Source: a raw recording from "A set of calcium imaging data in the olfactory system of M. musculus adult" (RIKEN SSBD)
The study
Two-photon GCaMP imaging in living adult mice, at several stages of the olfactory system, compares activity during nasal airflow and during odors at several dilutions.

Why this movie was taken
It is one trial of a concentration series that also includes octylamine 1:100 and 1:300, 'Pna' (probably phenethylamine) 1:100 and a blank. The mouse is tracheotomized, with artificial sniffing (one cycle per 0.6 s, inferred). GCaMP3 reports calcium in olfactory bulb mitral/tufted cells (dendrites in glomeruli, inferred). The odor is octylamine 1:2700, read from the file label. Stimulus times are not recorded; onset near 55 s is inferred from sampled trials of the series, and no offset is given. Both panels show the same 509 x 24 µm strip (0.66 µm per pixel). Top: fluorescence in gray. Bottom: dF/F against the mean of 48-53 s; black no change, red +30%, yellow +80%, white +150% or more, blue -25%, cyan -50%. Frames are 0.106 s apart, each the mean of 3 scans, from 48.0 to 69.8 s of a 73 s recording. The dF/F is blurred (4 µm), with no detector offset subtraction and no motion or bleaching correction.

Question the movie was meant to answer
Does fluorescence change around the time of this odor dilution, and if so where, when and in which direction?

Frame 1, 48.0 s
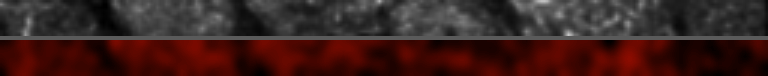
The tissue is the input layer of the olfactory bulb, where sensory neurons sharing one odorant receptor converge on a glomerulus and excite the apical dendrites of its mitral and tufted cells. GCaMP3 in those dendrites reports calcium entering through glutamate receptors and voltage-gated channels during synaptic drive and spiking, while periglomerular and short-axon cells can hold that drive down. The strip crosses about six textured patches of neuropil, probably separate glomeruli, divided by dark gaps where little indicator is expressed, perhaps juxtaglomerular cell bodies or vessels.

Because the tracheotomy lets breathing bypass the nose, artificial sniffing alone sets nasal airflow, and airflow itself is known to drive some sensory neurons, partly through mechanosensation [PMC7378796]. The experiment asks whether dilute octylamine, an amine, adds to or suppresses this ongoing activity, and in which glomeruli.

The odor has probably not arrived yet. Even so, most patches sit slightly above their own 48-53 s mean, by roughly 10%, with less elevation in the gaps and the last patch. This shared rise could be one phase of a sniff-driven calcium cycle, but spontaneous activity, slow drift or small tissue movement could also produce it; a single frame cannot tell.

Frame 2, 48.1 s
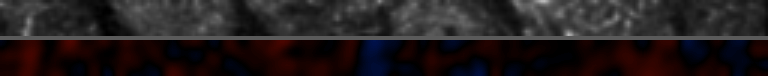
The mitral and tufted dendrites have returned close to their resting level almost everywhere at once. The shared elevation of about 10% is mostly gone within about 0.1 s, leaving a faint mix of slightly raised and slightly lowered spots that do not follow the glomerular patches.

A fall this quick does not rule out calcium. GCaMP3 lets go of calcium with a half-time near 0.13 s at body temperature [PMC4630588], so dendrites whose airflow-driven input has just ended could lose several percent in one frame. Glomeruli fed by different receptors would then have to fall together, which a common airflow pulse could arrange. A brief axial movement of the tissue or a fluctuation in brightness would also look like this; the neuropil texture stays in place, so sideways movement is small.

The one lowered band, between two central patches, is faint and no larger than this flicker, so I would not call it inhibition. Nothing here suggests an octylamine response, consistent with the expected later onset.

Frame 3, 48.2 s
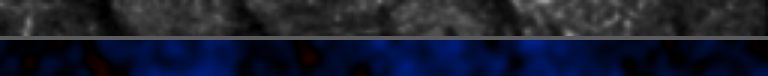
Fluorescence in the mitral and tufted dendrites keeps falling and now sits roughly 5-10% below the 48-53 s mean across much of the strip. The drop is clearest in the second patch, the central patch and the patch beyond it, and weaker in the dark gaps and end patches. That pattern does not prove a dendritic origin, because undimmed detector offset would also shrink dF/F where little indicator is expressed.

Three frames now form one continuous decline. About 0.2 s of fall would fit part of a 0.6 s cycle in which airflow-evoked input fades, calcium is cleared and the indicator follows. Because the patches fall nearly together, axial tissue movement, perhaps tied to breathing or pulse, remains possible. A rebound repeating every 0.6 s would show rhythm, but would not alone separate the two. This shared dip is not evidence of inhibition or of an octylamine response.

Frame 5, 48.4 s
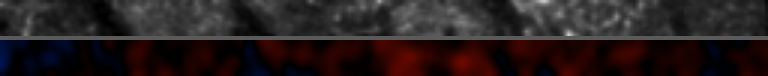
The mitral and tufted dendrites have swung from below to above their resting level, most strongly in the central patch. Fluorescence was still about 5-10% low at 48.3 s, deepest in the second patch, then rose within about 0.1 s to some 5-10% above the mean in the central patch and a few percent in the second patch and those beyond the centre. The first patch stays slightly low.

A quick rise after a slower fall is the shape expected if each sniff delivers a burst of airflow-evoked glutamate that opens calcium channels in the dendrites, followed by clearance. The indicator allows it: GCaMP3 brightens with a half-time as short as 35 ms but dims with one near 130 ms [PMC4630588]. The uneven rebound, perhaps reflecting different airflow sensitivity among glomeruli, also favours this reading, although axial movement could affect patches unequally. The rise is still under way, so the length of the cycle cannot be read yet. This is well before the expected odor onset, so octylamine is unlikely to be the cause.

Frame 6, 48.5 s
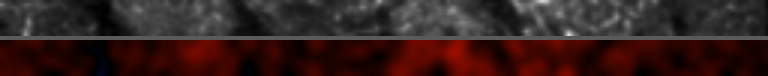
The mitral and tufted dendrites are still gaining fluorescence, and the rise now reaches nearly every patch. The central patch holds the highest level, about 13% above the 48-53 s mean and a little more at its brightest spots. The second patch climbs to about 8%, and the first, slightly low one frame ago, is now slightly raised. The gap between those two stays near baseline.

The upswing now spans at least two frames, and the first patch follows the centre by about 0.1 s. If each sniff delivers airflow-evoked glutamate, such a lag could reflect glomeruli whose sensory neurons differ in sensitivity or latency. The high-to-high interval is now about 0.5 s, close to the 0.6 s sniff. Still, one lag is barely beyond flicker, and uneven axial movement could produce it. Octylamine remains an unlikely cause this early.

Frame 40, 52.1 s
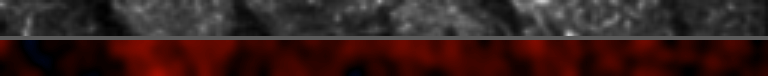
The mitral and tufted dendrites are still cycling around the same resting level, with no sustained gain or loss since 48.5 s. Fluorescence falls from about 10% above the mean to about 10% below over roughly 0.2 s, stays low briefly, then recovers by 52.1 s. The cycle repeats every 0.60 s, matching the inferred sniff, so nasal airflow probably paces it. The troughs are then the low phase between airflow-driven inputs, not inhibition.

The first patch lags again: cycle after cycle it rises and falls about 0.07 s behind the second. The second patch swings by about 11% either way, the sixth by only 4%. Glomeruli that differ in timing and depth point to airflow-evoked glutamate release from sensory neurons of differing latency or sensitivity, and sideways tissue movement is under 0.1 µm. Axial movement locked to the airflow could still contribute.

The second and central patches move in step, the second slightly more strongly. There is no sign yet of an octylamine response.

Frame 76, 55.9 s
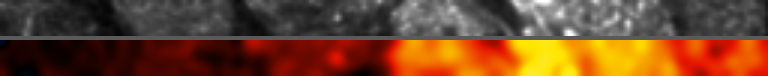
The mitral and tufted dendrites are now responding strongly and selectively, most likely because octylamine has reached the nose: the change begins at 55.0 s, the inferred onset. The fifth patch jumps first, from baseline to about 60% within two frames, with the second patch just behind it and the fourth and sixth 0.1-0.2 s later. By 55.7 s the fifth stands near 90% and the fourth and sixth near 50-60%. All three stay raised throughout a sniff cycle, probably because glutamate release outlasts each inhalation or calcium is not cleared before the next. Sharp borders along the patches, with the neuropil texture still in place, argue for glomerulus-specific input rather than tissue movement.

The second and third patches remain phasic: the second peaks at about 40% near 55.6 s, while the third waits half a second and reaches about 24% near 55.8 s. Sensory neurons with different receptors may be driven at different latencies.

The first patch misses most of one airflow cycle, staying up to 10% low until 55.6 s, then returns to baseline. Lateral inhibition through periglomerular or short-axon cells is possible, but one cycle cannot establish it.

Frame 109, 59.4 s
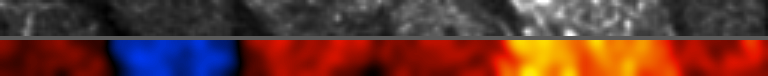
The glomeruli have now split into excited and suppressed groups. The mitral and tufted dendrites of the second patch, phasically excited near 55.6 s, slip below baseline from about 57 s and by 59 s stay there throughout a sniff cycle, between about 23% and 8% low. The loss stops at this patch's borders while its neighbours are level or raised, so bleaching or movement is unlikely. Falling below baseline implies that octylamine is removing ongoing calcium entry, perhaps airflow-driven. Odor blocking these sensory neurons is one candidate, and elsewhere suppressed mitral/tufted calcium nearly always came with reduced glutamate input [PMC8059884]; inhibition recruited by excited glomeruli is another. The airflow rhythm persists here at about half its earlier size, so some input still arrives.

The third patch has become steadily excited but phasic, swinging between about 7% and 30% with each sniff. The fifth eases from about 80% to 45-75%, the fourth falls from about 50% to 5-25%, and the sixth to 15-30%, probably through receptor adaptation or presynaptic inhibition. The series' blank trial also lifts the fourth and fifth by about 20-25% in this period, so that part may not need octylamine. The first patch now averages about 5% above baseline.

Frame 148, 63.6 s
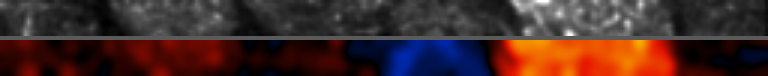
The octylamine response changes abruptly near 61-62 s, probably because the odor stops: several glomeruli switch together, about 6 s after onset. The fifth patch's mitral and tufted dendrites drop from a mean near 55% to about 35%, cycling between roughly 16% and 50%, with more of their calcium cleared between sniffs. The sixth returns to baseline by about 63 s and the third follows. Other trials of the series, including the blank, also shift near this time, which fits a timed delivery ending.

The second patch first sinks deeper, to about 33% low at 62.0 s, and loses its airflow rhythm for a cycle while neighbouring patches keep theirs. It then recovers its rhythm, swinging from 16% below to 11% above baseline by 63.6 s. Suppression that deepens just as the fifth patch weakens argues against inhibition driven by that patch alone; blocked sensory neurons, or inhibition arising elsewhere, could explain it.

The fourth patch, excited earlier, now stays about 8-19% low throughout the cycle. Adapted sensory neurons, lingering presynaptic inhibition or hyperpolarization after firing could leave such an undershoot; bleaching is unlikely, since neighbours return to baseline. The first patch, which had been creeping up, peaks at about 24% near 61.2 s and then falls back.

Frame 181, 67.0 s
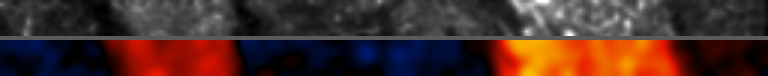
The second patch's mitral and tufted dendrites have gone from recovery to overshoot: fluorescence now swings from about 5% below to 25% above baseline each cycle, against about 12% either way before odor. Most of this is a raised mean, about 10% above rest, with a rhythm only modestly larger. Earlier suppression may have left its sensory terminals or dendrites more responsive to airflow, through recovered glutamate release or post-inhibitory rebound. Low-level octylamine acting on these sensory neurons could look the same.

The fifth patch has stopped declining, cycling between roughly 20% and 55%, each swing about twice as large as before odor. Residual odor or lasting excitability of its inputs could sustain it; slow clearance alone fits poorly, because the level no longer falls.

The fourth patch still stays low, by about 5-20%, and still cycles. The third keeps a smaller airflow rhythm on a mean that has slipped to about 6% low; weak loss of ongoing input there cannot be separated from slow drift. The first and sixth stay near baseline.

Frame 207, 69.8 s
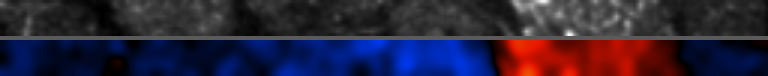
The glomeruli have settled into a stable late state: the current drop from 67.0 s is mostly the low phase of an airflow cycle, not an abrupt end to the octylamine response. Mitral and tufted dendrites in the fifth patch rise from roughly 22% to 53% above baseline over about 0.2 s, then fall back by 69.8 s. Their calcium therefore remains elevated even between sniffs, as expected if residual octylamine still drives these sensory neurons or excitation outlasts the odor.

The second patch still peaks 20-25% above baseline and dips about 5% below. Its overshoot has now lasted over 5 s, which makes brief post-inhibitory rebound unlikely; lasting sensitization or weak odor drive fits better.

The fourth patch nears baseline mid-cycle, then falls 15-18% low, so airflow input probably persists beneath a lowered level. The third also touches baseline only at its peaks, its mean staying about 6% low; this small, steady loss could be weakened input or slow drift. Overall, octylamine apparently evoked excitation and suppression that differed by glomerulus and time.

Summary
Sensory neurons sharing one receptor release glutamate in a glomerulus, and calcium entering mitral/tufted dendrites brightens GCaMP3. Artificial sniffing probably paces much of this input: from 48 to 55 s, the roughly six patches cycled every 0.60 s, within about 4-13% of rest, with the first patch lagging by about 0.07 s. Sideways movement was negligible; axial movement was not measured.

At 55.0 s the fifth patch rose within two frames, peaking near 90% at 55.7 s. The fourth and sixth reached 50-60%, and the second about 40% before falling back. The third followed and stayed phasically excited, at 5-30%, until about 62 s. From about 57 s the second sank below baseline, reaching 33% low at 62.0 s. Near 61-62 s several patches switched together: the fifth stepped down, the sixth and third returned toward baseline, the fourth passed to about 10% low, and the first, which had crept up, peaked at 24% and fell. Afterward the second cycled about 10% above rest and the fifth held near 35-40% to the end.

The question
Largely answered for this trial. Fluorescence changes at 55.0 s, most strongly in the fifth patch, then the fourth, sixth, second and third, and it moves in both directions: the second patch turns from excitation to suppression and the fourth later sits below baseline. Changes respect patch borders, so movement or bleaching cannot readily explain the largest ones.

The blank trial is not silent. Its fourth and fifth patches rise by about 25% from roughly 56 s and drop back near 62 s, perhaps from carry-over odor or an airflow change. The onset at 55.0 s, the fifth patch's size, the second patch's suppression and overshoot, the third and sixth patches' larger responses and the late elevation of the fifth all exceed the blank; some of the fourth patch's excitation may not be octylamine. Most trials also shift near 61-62 s, so delivery probably lasted about 6 s, but no times are recorded and each condition is a single trial.

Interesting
1. The second patch's sign depends on dilution in single trials: near 60-61 s it averages about 20% above baseline at 1:100, slightly below at 1:300 and 18% below at 1:2700, with no change in the blank. Weak drive may block these sensory neurons or recruit inhibition that strong drive overcomes; elsewhere, suppressed mitral/tufted calcium nearly always accompanied reduced glutamate input [PMC8059884]. Trial order could also matter. Imaging sensory terminals and dendrites together, in randomized repeats, would tell.

2. The fifth patch's sniff rhythm is about twice as large after 62 s as before odor, on a level that stops declining, whereas in the blank it falls below rest. Lingering odor or sensitized, airflow-driven terminals could do this. I am confident of the pattern. A photoionization detector would show when odor leaves; pausing airflow would test whether the elevation needs sniffing.

3. The first patch's lag before odor recurs in all five trials, at about 0.04-0.09 s, and the fifth patch's rhythm is weaker in the blank although its neighbours' is not. Both favour airflow-driven input over tissue movement. Changing sniff rate, with faster imaging and a calcium-insensitive red reference, would test this.

